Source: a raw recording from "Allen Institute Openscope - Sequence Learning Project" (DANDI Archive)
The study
Head-fixed mice on a running wheel passively watch three 2 s natural movie clips (A, B, C) while two-photon microscopy images four visual cortical areas at two depths each. Random-order sessions come before and after training in the fixed order A-B-C. It asks whether cortical neurons come to predict a learned sequence, and whether this is common to several areas.

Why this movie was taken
It is one excerpt of many, not chosen for its content, and may be uneventful. Awake male mouse 695164 (139 days, Cux2-CreERT2;Camk2a-tTA;Ai93) is 7 min into a training session with none earlier on record (repeats 66-76 of 500). The field is posteromedial visual cortex (PM), 235 µm deep. GCaMP6f in upper-layer excitatory neurons brightens when a cell fires. Left: fluorescence; right: dF/F against each pixel's median in this clip, 0% black to +39% white. Flickering speckle is noise. 142 frames over 59.32 s, about 0.42 s apart, each averaging 4 raw frames, so fast events are blurred; smoothed, motion-corrected by the authors; 1.17 µm pixels. Clips run back to back: C at 0.8 s, A at 2.8 s, B at 4.8 s, and so on. Running was recorded mainly at about 15-24 s (3 s means 21, 26, 8 cm/s), otherwise 0-2 cm/s.

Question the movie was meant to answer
Which cells change in fluorescence, when, and is there any relation to the clips or to running?

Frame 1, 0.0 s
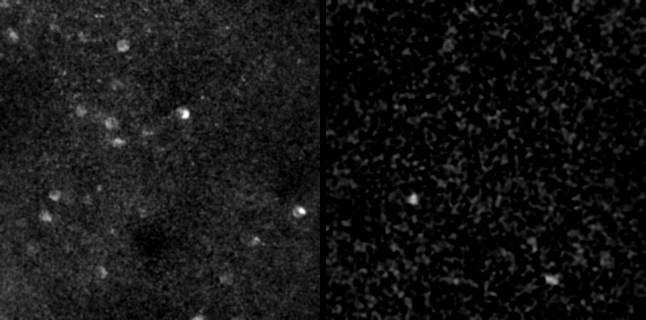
These are layer 2/3 excitatory neurons in area PM, a higher visual area, in an awake mouse that is nearly still. PM cells integrate input from primary visual cortex, other cortical areas and thalamus, under local inhibition and state-dependent neuromodulation. When a cell fires, calcium enters through voltage-gated channels and binds GCaMP6f, which brightens within tens to hundreds of milliseconds and dims over several hundred more as calcium is cleared. The signal therefore reports bursts better than single spikes.

The experiment asks whether repeating A-B-C lets cells anticipate the next clip. At about the 66th repeat, any learning would be early, and one minute in one area cannot show it.

At this moment, about 1.2 s into clip B, the population is mostly quiet. Roughly fifteen somata stand out from the neuropil, yet only two are clearly above their own median, one left of centre and one lower right; both are dim at rest. The two brightest somata show no clear dF/F rise, so their brightness probably reflects more indicator or higher resting calcium. Sparse firing is typical of layer 2/3. Whether the two active cells are responding to B or firing spontaneously cannot be told from one frame. The dark patch low in the field is probably a blood vessel or its shadow.

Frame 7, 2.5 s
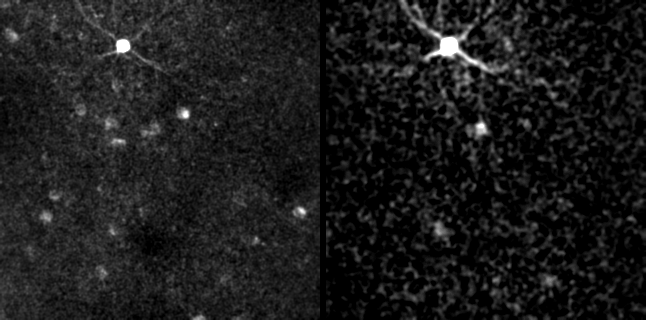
One layer 2/3 neuron near the top of the field fires twice, the second time much harder. Its soma is already brightening before C starts, exceeds the display ceiling at 1.3-1.7 s and dips below it by 2.1 s, as calcium clearance outpaces entry. By 2.5 s the soma is saturated again and several dendrites light up with it. This probably reflects a strong burst whose spikes back-propagated into the dendrites and opened voltage-gated calcium channels there; dendritic inputs may have helped trigger it, but both compartments rise within one frame, so their order is unresolved.

The neuropil brightens at 2.5 s too, most around this neuron, so shared input may accompany the burst. A soma in the central cluster also rises to about 33%, with a weaker rise (20%) in one beside the dark patch. Of the two cells active at the start, the left one halves within a frame, while the lower-right one stays active until about 1.3 s and is weakly raised again at 2.5 s.

The large burst comes about 1.7 s into C while the mouse is nearly still, so running is an unlikely trigger. A response to late C, anticipation of A and spontaneous firing all remain possible; later repeats may help separate them.

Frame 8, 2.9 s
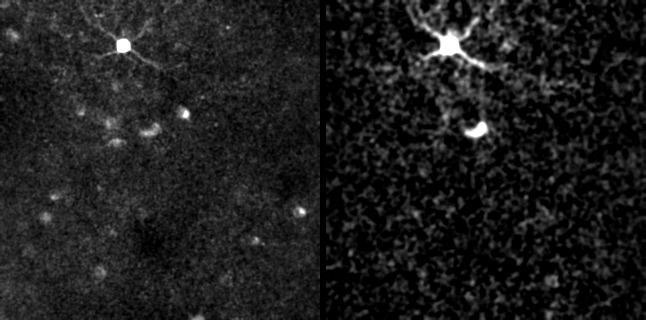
A second part of the central cluster has joined in, with calcium now above the display ceiling along a crescent. At 2.5 s only one end was clearly active, at about 33%; by 2.9 s that end saturates and the other end, about 12 µm away, rises from 12% to nearly the ceiling. Such unequal timing favours two touching neurons firing close together. One soma with GCaMP6f largely excluded from its nucleus could also look like a crescent, but the tissue has not shifted.

The upper neuron is still saturated and its dendrites remain lit, with one upper branch clearer. Continued firing or slow clearance from the earlier burst would both do this, and saturation hides which. The neuropil is still raised, most around this neuron. The weaker cell beside the dark patch has faded.

Clip A began at 2.8 s, but the upper neuron and the first central end were active by 2.5 s, so A did not start either event. It could have added to the second end's rise, though A's onset falls too close to this averaged frame to tell. Overlap in neighbouring cells does not show that they are connected.

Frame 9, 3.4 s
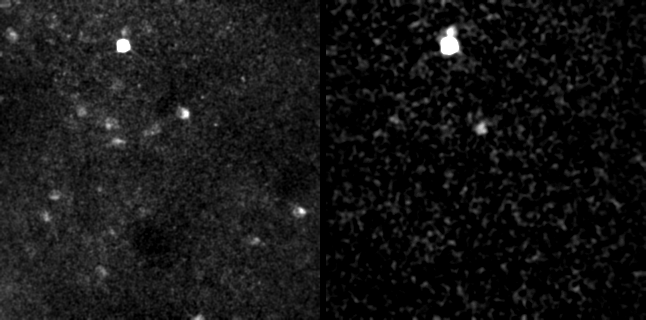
The upper neuron is clearing calcium from its dendrites faster than from its soma. By 3.4 s its branches have fallen within one frame from about 28% to 4%, near background, while the soma still exceeds the display ceiling. Thin dendrites have more membrane per unit volume, so pumps there can lower calcium sooner; in neocortical slices, dendrites about 1 µm wide cleared with a time constant near 0.2 s (PMC2034355), which would allow this drop. Resting neurons keep their position and sharpness, so a focus shift is an unlikely cause. The strong burst has probably ended or weakened, though saturation could hide continued somatic firing. A small spot just above the soma behaves differently: it brightens from 16% to 27% as the branches dim, so it is probably a neighbouring cell or process rather than the base of a dendrite.

The surrounding neuropil has also fallen back. In the central cluster, one end of the crescent drops to background while the other, the end that rose first, still holds about 27%; that uneven fading again favours two neurons.

At 0.6 s into A, no other neuron shows a convincing new rise, so this presentation's onset recruits no obvious group of cells here. One presentation cannot exclude weak or sparse responses.

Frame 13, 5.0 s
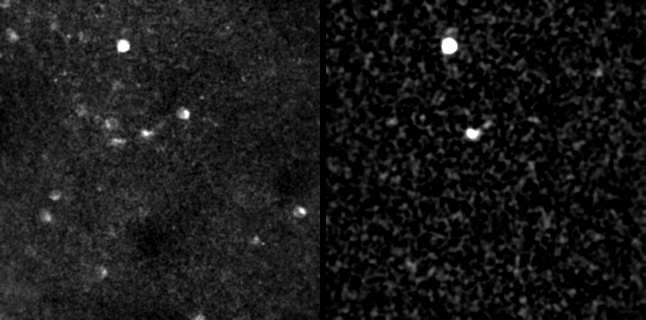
A different part of the central cluster fires at about 0.2 s into clip B, after the earlier event there has cleared. The fading patch reaches background by 4.2 s and is barely raised at 4.6 s. At 5.0 s the new signal peaks about one soma's width toward the other end of the former crescent, beyond the display ceiling, with a weaker spot back along it. Neighbouring somata have not moved, so this favours two adjacent neurons over a tissue shift. B's onset may have driven this rise, but anticipation late in A or spontaneous firing is also possible, as frame averaging blurs the start.

The upper neuron's soma stays saturated throughout A. The small spot above it fades by 4.2 s and is weakly raised again by 5.0 s while the branches stay dark, which fits a separate cell or process better than a dendrite base emptying once. Such prolonged somatic calcium suggests continued firing, though slow decay from a very large burst would also stay above this low ceiling. The mouse is still nearly stationary, so running does not explain either signal.

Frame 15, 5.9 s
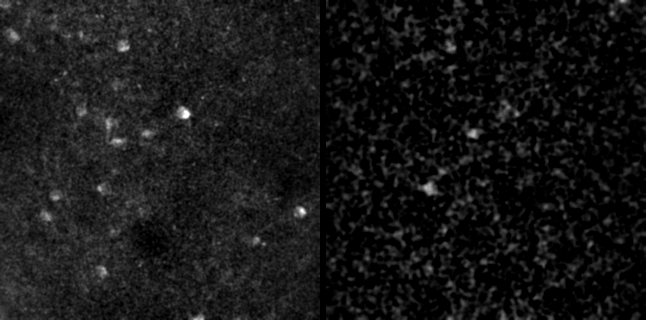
The upper neuron's long event is ending as calcium finally falls in its soma: part still exceeds the ceiling at 5.5 s, and by 5.9 s it is down to about 14%. This steep fall favours continued firing through much of A over a slow tail from the 2.5 s burst, since the same soma clears quickly once its signal drops. Firing probably weakened near the A-to-B change, but whether B suppressed it or the event simply ended is unclear. The central cell drops from saturation within one frame and then holds near 21% at both 5.5 and 5.9 s instead of decaying further, so it probably keeps firing at a lower rate after its burst.

A different soma, left of centre and above the dark patch, rises to about 23% at 5.9 s, having been at background at 5.5 s. The left cell active at 0.0 s lies about 20 µm away, so this is probably another neuron, and the two rises do not count as a repeat. Its rise comes 1.1 s into B, so a response to that part of the clip is possible, but one occurrence cannot show it. The mouse is still nearly stationary.

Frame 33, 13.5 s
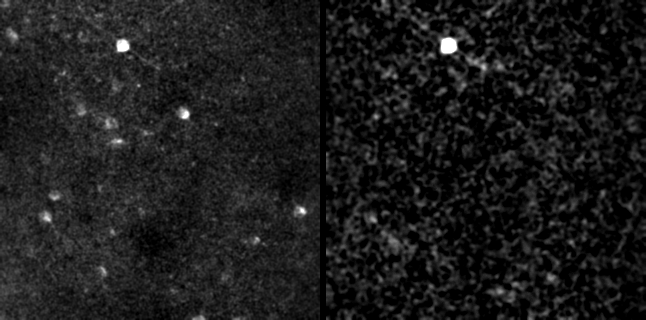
The upper neuron now looks like a candidate for clip-related firing, because its activity returns at similar points in the sequence. Its soma is quiet at 7.2 s, early in C, and bright at 8.4 s, late in C. It falls to about 9% by 10.1 s, is saturated at B's onset (10.9 s), dips to 12% at 12.2 s, and is saturated again by 13.5 s, 0.7 s into C. Dendrites light up with this last rise, suggesting a strong burst that again spread into them. Activity from C into early B, then a lull, roughly matches the previous cycle; the mouse has been nearly still, so running does not explain it. Visual drive, anticipation and a chance rhythm remain possible.

The central cell active at 5.0 s also repeats, about 0.1 s into B at 10.9 s; averaging cannot separate a fast B response from firing late in A. The left-of-centre soma nears the ceiling at 6.3 s, bursts again at 7.6 s, 0.8 s into C, and peaks at 10.5 s, about 0.3 s before B. Bursts in all three clips weaken a response to one part of B.

At 13.5 s the neuropil brightens across the whole field, as it did during the first dendritic burst, possibly from diffuse input or arousal.

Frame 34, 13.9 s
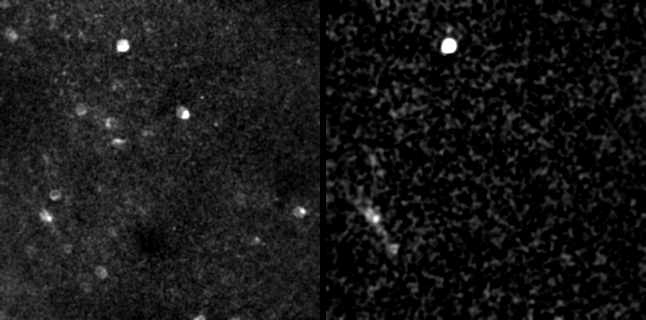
A neuron near the field's left edge is becoming active. Its soma was only modestly raised at 13.5 s, at about 14%, and is now at 26%, with a weaker trail of signal running diagonally to a second spot. The trail may be calcium in its dendrites, or a process passing a small neighbouring cell.

The upper neuron repeats its earlier pattern: its branches fall from about 12% to near background within one frame while the soma stays saturated. This again fits faster calcium clearance in thin dendrites, and resting neurons show no consistent change in sharpness or position that would point to a focus shift.

The diffuse neuropil rise has largely gone within about 0.4 s, so it was brief and gives little support for sustained arousal. Its timing with the upper neuron's dendritic burst, now seen twice, could mean shared input to many processes. This is about 1.1 s into C and about a second before the main running period. The left cell could be responding to C, to pre-movement arousal, or to neither.

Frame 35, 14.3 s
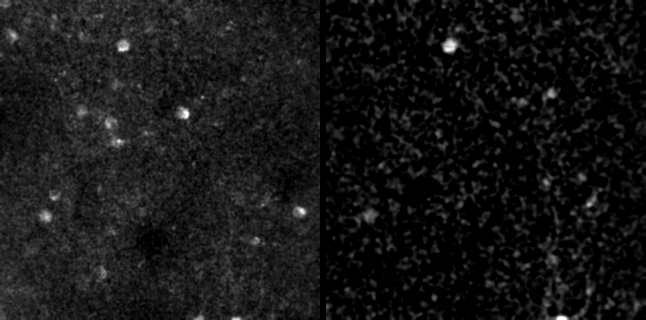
A layer 2/3 neuron at the lower edge of the field fires strongly, 1.5 s into C. Its visible part goes from near background to near or above the ceiling within one frame, and faint strands running up into the field brighten with it. These are probably its dendrites filling with calcium as spikes spread into them. It had fired more weakly at 10.1 s, late in A, and slightly around 12.6 s, so late C is not its only active time. Small spots farther up on the right also rise weakly; they could be other somata or processes.

The left cell's activity was brief. Only a broad, dim rise of about 11% remains over its soma, and the trail and second spot are gone, as calcium clearance would produce.

The upper neuron's soma is dimming as calcium clearance overtakes entry. It was rising or bright at this phase of the two earlier Cs, which weakens my case for tight clip locking. Sustained running is about to start, so pre-movement arousal could contribute to the new firing, as could C or chance.

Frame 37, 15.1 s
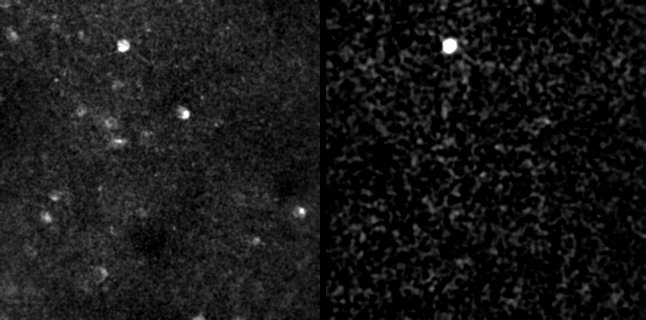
The upper neuron fires again as the mouse begins its main running period. Its soma is still partly raised at 14.7 s, just before A, then exceeds the display ceiling at 15.1 s, about 0.3 s into A. Calcium had not fully cleared, so this is a new burst on top of the last one's tail. A faint thin branch leaving the soma probably shows some calcium entering a dendrite. A's onset and running nearly coincide here, so either could contribute. The same cell was saturated in early A at 3.4 s while the mouse was nearly still, so running is not required, but its repeated bursts also fit spontaneous firing.

The lower-edge neuron's event was brief: only a small remnant is left at 14.7 s and none at 15.1 s. A second soma on the same edge, about 40 µm away, stays at its resting brightness. The left cell and the weak spots on the right have also faded. So far, running onset has not recruited an obvious group of cells.

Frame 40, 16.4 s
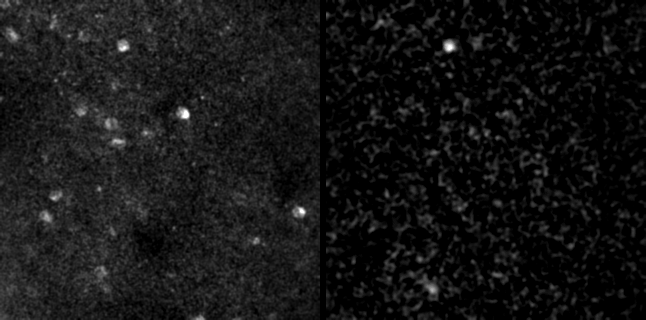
The upper neuron's new burst peaks and then weakens within this A clip, even though the mouse is probably still running. At 15.6 s its soma looks larger and short, faint branches leave it, so calcium probably entered the nearest dendrites as well. The branches are gone by 16.0 s, and at 16.4 s the soma drops below the display ceiling as clearance overtakes entry, though it is still raised by about 31%. This decline begins before B starts at 16.8 s, so B's onset did not cause it, and running did not hold firing at its peak.

A few cells rise weakly together at 15.6 s: a small spot far to the right (21%), the lower-edge neuron again (15%) and the second soma on that edge (12%). All have faded by 16.4 s. They come soon after running begins, but are too weak and few to call a recruited group. At 16.4 s another signal, about 19%, appears below the dark patch, just beneath a resting soma; it is probably a weakly active neighbour, since the tissue has not visibly shifted. In mouse V1, running often boosts visual responses, but here it still recruits no obvious group.

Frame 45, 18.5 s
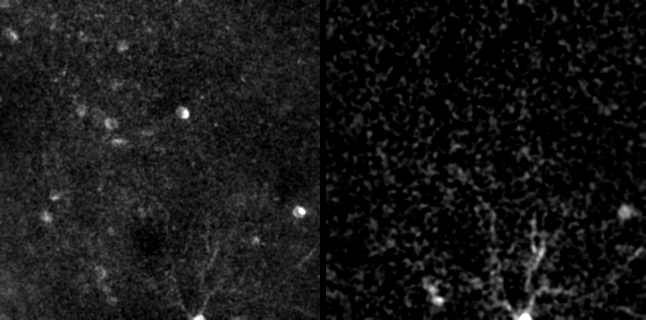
A second neuron on the lower edge, about 40 µm from the one that fired at 14.3 s, fires a strong burst, and calcium enters much of its visible dendritic tree. Its soma was a faint resting cell and goes from background at 18.1 s to saturation at 18.5 s, with several branches lighting up, one of them forked. Back-propagating spikes probably opened dendritic calcium channels, though local dendritic spikes may add. This is 1.7 s into B during fast running. The first lower-edge neuron stays quiet, so this burst says nothing about that cell's relation to late C.

The bright resting soma at the right edge fires near 17.7 s, then partly clears. The small cell below the dark patch flickers, nears the ceiling at 18.1 s and stays raised as a neighbouring spot joins it at 18.5 s, so real activity now seems likelier than tissue movement.

The upper neuron re-brightens at B's onset (16.8 s), drops by half at 17.2 s and is at background by 18.1 s. Quiet during B therefore recurs, whether from suppression or from its bursts simply ending. Running may raise excitability, but these cells fire at staggered times, not as one group.

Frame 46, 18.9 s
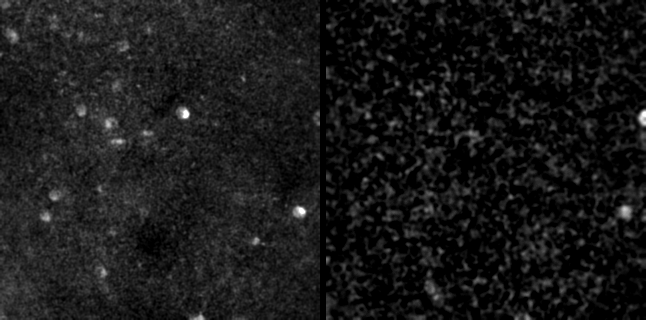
A neuron cut off by the right edge, well above the bright resting soma, now appears active: it goes from background to near saturation within one frame. Its dark centre fits GCaMP6f excluded from the nucleus. It is still dim in raw fluorescence, so a low baseline makes a modest calcium rise look large. C began only 0.1 s earlier, so a C response, late-B activity and running all remain possible.

The second lower-edge neuron loses its dendritic signal, and its soma falls from saturation to about 11%. Other somata here have also dropped by well over half between frames, and resting neurons keep their position and sharpness, so calcium clearance after a burst that stopped explains this better than tissue movement.

The bright resting soma stays raised, at about 24%, while the cell below the dark patch weakens. The neuropil brightens slightly across the field, which may reflect diffuse input or running-related arousal. Activity during fast running thus remains limited to a few cells.

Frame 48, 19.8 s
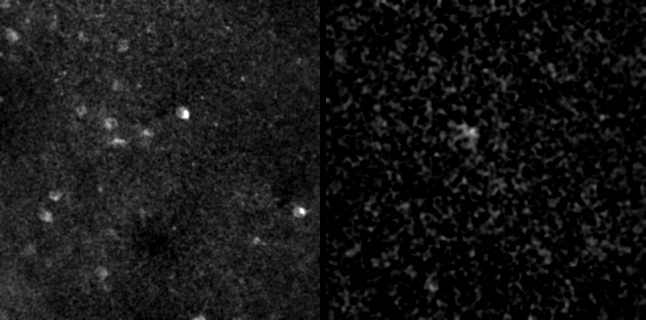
The few active neurons are going quiet while the mouse is still running fast, so running does not keep them firing. The right-edge neuron was only briefly bright: its ring dims and shrinks to a small spot by 19.4 s and is gone by 19.8 s. That course fits a short burst followed by calcium clearance. The bright resting soma below it stays raised at 19.4 s, then returns to near its median. The second lower-edge neuron rises slightly at 19.4 s, to about 18%, and is then at background, so it may have fired a few more spikes. The small cell below the dark patch is only weakly raised.

Meanwhile, the rightmost resting soma of the central cluster brightens modestly, reaching about 20% at 1.0 s into C. It is the cell that fired at B's onset at 5.0 and 10.9 s, and it has been weakly raised since 18.9 s, at the start of C. It is patchy but persists over three frames, so slight firing is the likeliest reading; activity in C loosens its link to B. C's onset again recruits no obvious group.

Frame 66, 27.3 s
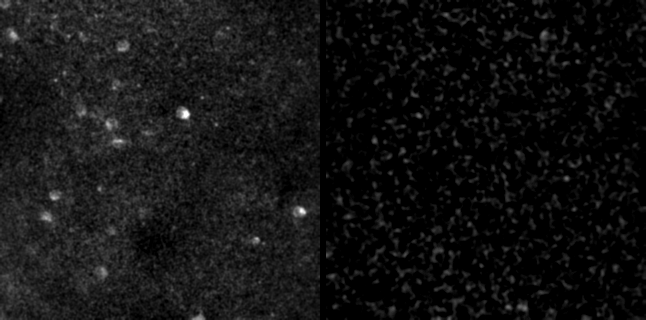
Layer 2/3 activity stays sparse as running slows and stops, with the central cluster active twice. Just before A, at 20.6 s, the right-hand of its two adjacent neurons begins to rise; it peaks at 21.0 s and is gone by 21.4 s. It fires more strongly at 23.6 s, 0.8 s into B, and clears by 24.8 s. Separate bursts with calcium clearance between them fit best. Its partner, about 12 µm away, was the cell that fired at B's onset at 5.0 and 10.9 s; that partner stays quiet at this B's onset, which weakens its link.

The strongest late event comes after running has ended: a neuron at lower left reaches about 34% at 25.7 s, 0.9 s into C, and clears by 27.3 s. A small soma at upper right rises briefly at 25.2 s, and the lower-right neuron is weakly raised around 23-24 s. These cells fire one after another, not as a group.

By 27.3 s, 0.5 s into A and with the mouse nearly still, activity is almost absent. A's onset does not reliably trigger strong firing here, and quiet after running could be coincidence.

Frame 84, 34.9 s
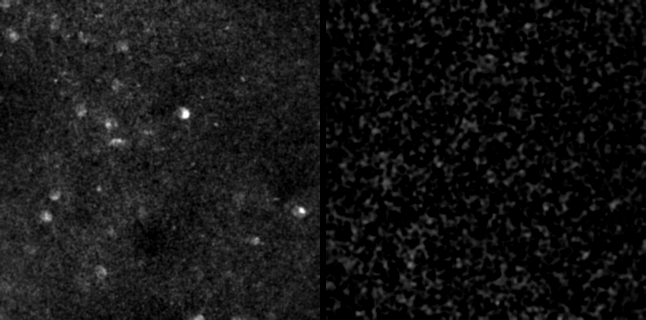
Layer 2/3 cells take turns firing while the mouse stays nearly still, so sparse, staggered activity needs no running. The upper neuron fires for the first time since early running: it reaches about 31% at 28.2 s, late in A, saturates at 29.0 s, just into B, and has cleared by 29.9 s. Firing from late A into B's onset, then a lull in B, fits its earlier pattern loosely, though it missed the previous A-to-B change.

By 29.9 s, 1.1 s into B, the soma left of centre above the dark patch is saturated, as it was nearing saturation at this phase around 6 s, which revives a possible B response. It fires again at 32.0 s, 1.2 s into C, and at 34.5 s, 1.7 s into A, each time near or above 27%, so separate bursts in all three clips argue against B tuning.

At 32.4 s, 1.6 s into C, the lower-edge neuron saturates, with a hint of raised strands above it, and fades by 33.6 s. It fired at this phase of C at 14.3 s too, so a response to late C gains some support.

A dim soma at far left rises at 31.5 s, and the left cell that fired at 13.9 s rises at 34.5 s. By 34.9 s, just after B's onset, nothing is clearly active, and the central cluster does not repeat its earlier onset firing.

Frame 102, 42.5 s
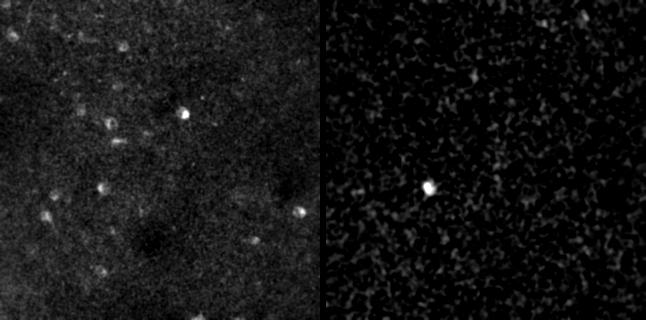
The neuron left of centre, above the dark patch, is now the most active cell, but it fires in every clip. It saturates at 36.2 s (1.4 s into B) and again at 42.1-42.5 s (1.3-1.7 s into B), following 29.9 s, so it has burst in the second half of B in three consecutive cycles. Yet it also reaches about 28% at 37.9 s, 1.1 s into C, and 29% at 40.4 s, 1.6 s into A, with its calcium clearing to background between bursts. Running is absent, so visual features late in B could strengthen its firing, but bursts roughly every 2 s also fit a cell in an active spell, with B giving only the largest.

The lower-edge neuron saturates from 38.3 s, 1.5 s into C, and stays high at 39.1 s, just into A. That makes a third late-C burst, but it fires again at 40.4-40.8 s, at the end of A, which argues against strict C tuning.

A small upper-left soma rises modestly at 40.0 s, the upper neuron reaches about 14% at 40.8 s, and a dim upper-right soma is raised at 41.2-42.1 s, in B. Layer 2/3 activity thus remains sparse and staggered.

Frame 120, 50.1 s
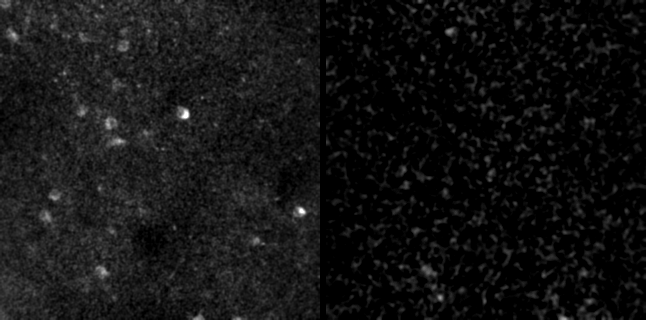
The left-of-centre neuron breaks its run of late-B bursts, weakening my case for clip-related firing. Its soma has cleared calcium by 43.3 s and stays at background throughout the next B (46.8-48.8 s) and into C.

Firing passes to other cells while the mouse is nearly still. The cell beside the dark patch that rose at 2.5 s reaches about 33% at 44.6 s, again in the last part of C, though two events are few. From 45.4 s a lower-right neuron fires, saturating at 46.3 s, 1.5 s into A, and fading by 47.5 s; it is the one active at 0.0 s, during B. The left cell that fired at 13.9 s rises at 46.3 s too, again with a diagonal trail, which supports dendritic calcium. Small elongated signals at upper right at 44.6-45.0 s may be processes of cells out of focus.

At 49.2 s the small spot above the upper neuron brightens to about 19% while that neuron is silent, so the spot is probably a separate cell or process. By 50.1 s, 1.3 s into C, only weak signals remain: that spot, the lower-edge neuron beginning to rise, and faint spots near the small cell below the dark patch.

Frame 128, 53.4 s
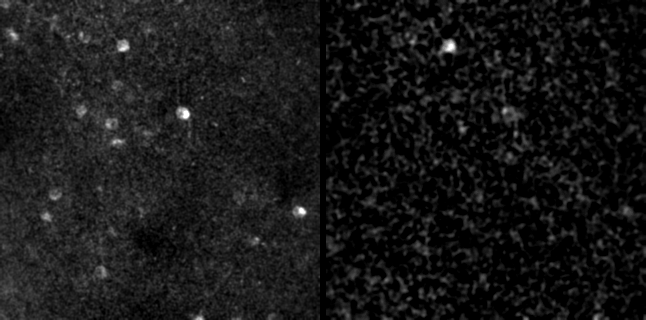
Firing passes from a lower-edge neuron to two distant cells while the mouse is nearly still. The lower-edge soma saturates at 50.5 s, 1.7 s into C, and nearly clears by 51.7 s. This is its fourth late-C burst, making it the better candidate for a response to late C or anticipation of A. It fires again at 52.6 s, 1.8 s into A, as it did late in A at 40.4 s, and its absence from other late Cs also argues against strict tuning.

At 51.7 s, 0.9 s into A, the upper neuron and the bright right-edge soma brighten together. The upper neuron falls to about 9% by 52.2 s and the right cell to near background by 52.6 s; both then fire again together at 53.0 s, 0.2 s into B, when the upper neuron saturates. Two shared bursts in a row make common input more plausible, though coincidence remains possible. Running is not required for the right cell's firing. B's onset could drive the second burst, but so could late-A or spontaneous firing.

At 53.4 s the brightest central soma rises modestly, by about 13%, probably from weak firing.

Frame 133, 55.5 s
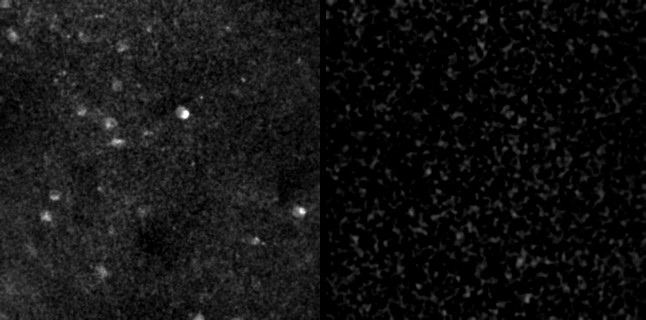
The upper neuron's burst ends, and activity passes to two other layer 2/3 cells during B before the field falls quiet. Its soma drops from near saturation to about 9% by 53.9 s, as fast a clearance as in its earlier bursts.

In that frame, 1.1 s into B, a resting soma on the left reaches about 28%. By 54.3 s only a broad, dim rise surrounds it, and this is nearly gone at 54.7 s. It lies about 27 µm from the left cell that fired at 13.9 and 46.3 s, so it is a different neuron, and this is its first clear burst. The broad rise could be its dendrites or surrounding neuropil.

The brightest central soma does fire: its rise persists, peaks near 28% at 54.3 s and fades through 55.1 s. Because this cell starts so bright, that percentage is a large absolute rise in fluorescence.

The lower-edge neuron is weakly raised at 54.7 s, at the end of B. The left-of-centre neuron shows no late-B burst, further weakening its case. At 55.5 s, 0.7 s into C, no cell is clearly active.

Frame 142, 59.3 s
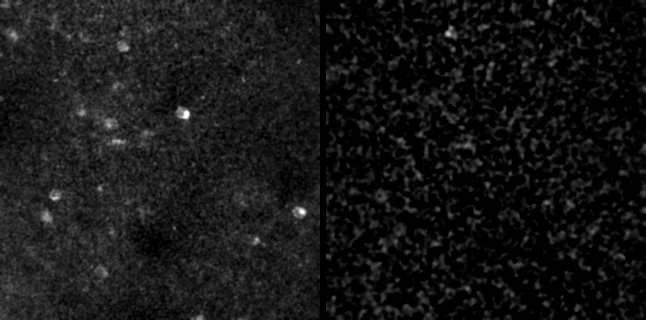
The lower-edge neuron fires late in C again, making it this minute's best candidate for clip-related firing. Its soma is bright at 56.4 s, 1.6 s into C, its fifth late-C burst, and follows the one in the previous cycle. About half the signal remains as A starts and it is gone by 57.2 s, so A did not trigger it. The mouse is nearly still. Late-C features or anticipation of A could drive it, but missed Cs and its bursts late in A argue against strict tuning.

The upper neuron brightens at 57.6 s, 0.8 s into A, and the right-edge soma one frame later; both are raised at 58.0 s and largely clear by 58.9 s. The same pair fired together at 51.7 and 53.0 s, which makes shared input more plausible. The left-of-centre soma also rises, to about 24% at 58.5 s, late in A, so its firing is again not confined to B.

At 59.3 s, 0.5 s into B, the small spot above the upper neuron is weakly raised while that neuron is near its median, as at 49.2 s. Firing stays sparse, and one minute cannot show sequence learning.

